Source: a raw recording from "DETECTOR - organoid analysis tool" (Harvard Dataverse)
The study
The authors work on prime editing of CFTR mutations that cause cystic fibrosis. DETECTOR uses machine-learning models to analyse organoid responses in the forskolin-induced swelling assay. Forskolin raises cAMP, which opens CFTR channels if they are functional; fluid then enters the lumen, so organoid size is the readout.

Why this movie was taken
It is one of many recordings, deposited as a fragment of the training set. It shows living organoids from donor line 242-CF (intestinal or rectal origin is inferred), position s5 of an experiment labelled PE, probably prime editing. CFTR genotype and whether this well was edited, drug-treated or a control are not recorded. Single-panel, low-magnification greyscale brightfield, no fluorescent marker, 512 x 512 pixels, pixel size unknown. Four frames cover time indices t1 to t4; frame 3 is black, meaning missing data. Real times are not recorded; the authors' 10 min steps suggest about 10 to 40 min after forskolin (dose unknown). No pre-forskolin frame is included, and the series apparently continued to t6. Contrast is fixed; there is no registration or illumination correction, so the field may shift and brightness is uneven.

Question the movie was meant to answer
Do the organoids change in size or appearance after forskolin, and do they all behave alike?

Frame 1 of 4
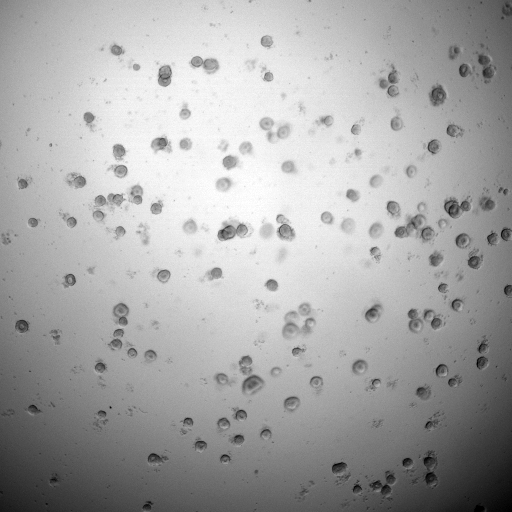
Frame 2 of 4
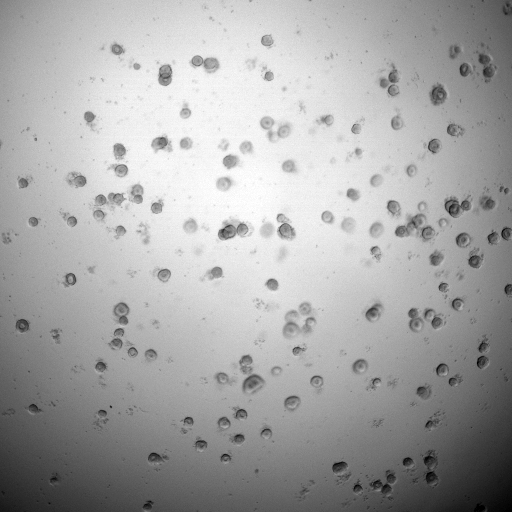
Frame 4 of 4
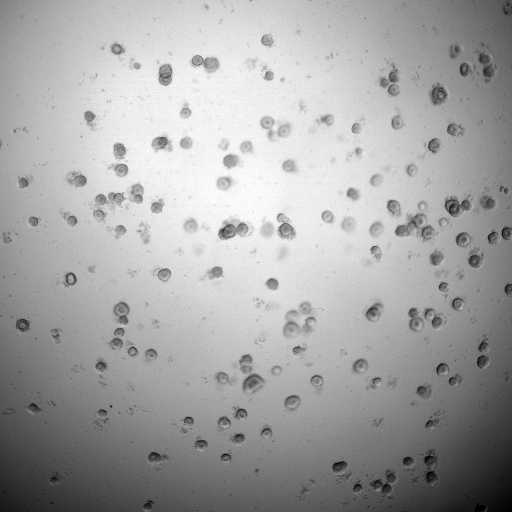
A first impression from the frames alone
One organoid opens its lumen about twofold while its outer outline grows little, as expected if fluid enters a shell of constant wall volume. Seen: the lumen fills very roughly a fifth of the cross-section in frame 1 and about doubles in area by frame 4, while the outer cross-section grows only about 7 to 20% and the wall looks thinner. Inference: for a spherical shell whose wall volume stays constant, doubling a lumen of that starting size should enlarge the outer cross-section by only about 11%, inside the measured range. That favours net fluid entry from outside over simple rearrangement of the wall, or water moving from cells to lumen, which should leave the outer outline nearly fixed. The organoid is small and oval, so the measurement is coarse. If real, outer area, the usual swelling readout, under-reports early secretion in thick-walled organoids.

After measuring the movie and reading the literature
One organoid's cavity doubles while its outline barely grows
In a single small cystic fibrosis organoid imaged after forskolin, the apparent cavity area nearly doubled while the outline grew about 9-15%, which fits fluid filling a thick hollow ball, but the idea that the wall volume stays constant failed in the only other organoid where it could be measured.

In the forskolin assay, fluid secreted through CFTR should inflate the organoid's cavity. The first reader saw one organoid whose cavity seemed to double while its outline grew little, and argued that a hollow ball with a wall of fixed volume should do just that.

What counts against the claim comes first. The tests it needs, z-stacks and a CFTR inhibitor or untreated control, cannot be run on these files. The one further organoid in which the wall rule could be measured, A in sister movie s28, breaks it: its apparent wall volume rises by 19-26%, and none of 18 edge definitions stays within 5% of constant. A starts with a dim lumen and has overlapping dark material, excluded by sector, so refraction could still explain part of this.

The observation itself holds, in one organoid. It is about 11 by 13 pixels, yet the lumen goes from 21 to 29 to 40 square pixels and the outline from 106 to 110 to 116. Across 24 edge definitions the outline grows 9-15%. Eleven of eleven isolated neighbours grew less at each of six edge definitions, though narrowly at two, and the organoid was chosen for its change.

Could projection or processing have made it? Contrast is fixed, and registration shifts were at most about 1 pixel. The organoid's edge softened to 84%, but neighbours softened similarly without growing. Blurring frame 1 by comparable amounts changes the outline by 3% at most and does not double the lumen; sharpening widens the lumen but shrinks the outline. Both lumen axes lengthen almost equally about a fixed centre. A shape change in depth remains possible because only one plane was recorded.

The interpretation is therefore only partly supported. A constant wall predicts 7-13% outline growth, overlapping the measured 9-15%; implied wall volume runs from -3 to +11%, within 5% of constant in 10 of 24 definitions. That disfavours a completely fixed outline, hence transfer of water from cells to lumen as the only process, but does not establish a constant wall. Fluid source and CFTR dependence are untested.

The record describes fluid driven into the lumen; the linked paper was not accessible. Lumen area as a fraction of organoid area is an established readout, and the nearest paper uses outline swelling for lower CFTR function than lumen fraction, against the claim that outline is simply the poorer measure. A single swelling organoid after prime editing is also in print, but this well's editing status is unknown. What remains new is single-organoid wall bookkeeping, with one compatible case and one contrary case. This is an ordinary luminal swelling event.

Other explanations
(1) Focus change or tilt. For: single plane; edge slope falls to x0.84 (0.463 to 0.391). Against: 11 neighbours fall similarly (x0.78-1.01) without growing; simulated blur that brings the slope to 0.415 or 0.284 (bracketing the observed 0.391) gives outer x0.99-1.03 and lumen x0.93-1.02, and sharpening that raises the lumen x1.19-1.25 shrinks the outline x0.98; both lumen axes grow x1.38 and x1.34 about a fixed centre. Gaussian blur is not true defocus, and tilt was not simulated. About 8%. (2) Water moving from cells to lumen, or wall rearrangement, at fixed outer volume. For: the wall looks thinner. Against: predicts x1.00 outline; measured x1.088 or more in 24 of 24 edge definitions. About 5% as sole cause; a contribution, or elongation hidden in depth, is not excluded. (3) Wall gains volume too. For: target median wall ratio 1.05, s28 A 1.22. Not separable from refraction bias at the inner edge; about 40% as a contribution. (4) Edge noise or JPEG: under 5%. (5) Non-CFTR or spontaneous lumen growth: untestable here, not excluded.

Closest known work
Nearest: PMC10572896 (passages opened): same assay; steady-state lumen area = lumen area over total organoid area at FIS t=0; vehicle CF organoids below 10%, healthy above 40%. Same: lumen read apart from outline. Differs: t=0, per well, no wall-volume test; and it says FIS covers lower CFTR function than SLA, which goes against a simple claim that outline is the poorer readout. PMC10937908 OrgaSegment (passages opened): brightfield segmentation, lumen relative to organoid area, F508del/class I below 5% to about 60% after VX-770 and forskolin; no constant-wall model in the passages read. PMC8356249 (passages opened): a single swelling organoid after prime editing; outer area reported. PMC12807866 (passages opened): forskolin enlarges lumina and lumen occupancy in pancreatic organoids. PMC8699884 (passages opened): forskolin swelling of iPSC intestinal organoids. Left as new: only a wall-volume bookkeeping of single organoids over time, which here is n=1 compatible and n=1 against.

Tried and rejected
Automated filled-blob areas lost the target to adjacent debris. Inner thresholds below 0.6 enter the wall; in s28 A those above 0.55 miss the dim lumen. s28 C lumen could not be traced at t0 and t1 (+-9 px2), so its apparent wall gain (x1.41) runs against the law but is not reliable. s28 B: an overlapping out-of-focus body; outer x1.006 by half-contour (predicted 1.027) but x1.06-1.13 by fixed thresholds in the free sector, so it decides nothing. The s28 null (n=69, mean 1.031, sd 0.055) includes responders and is not used. The 1% agreement from a check alone was rejected as evidence of a constant wall after the 24-definition grid.

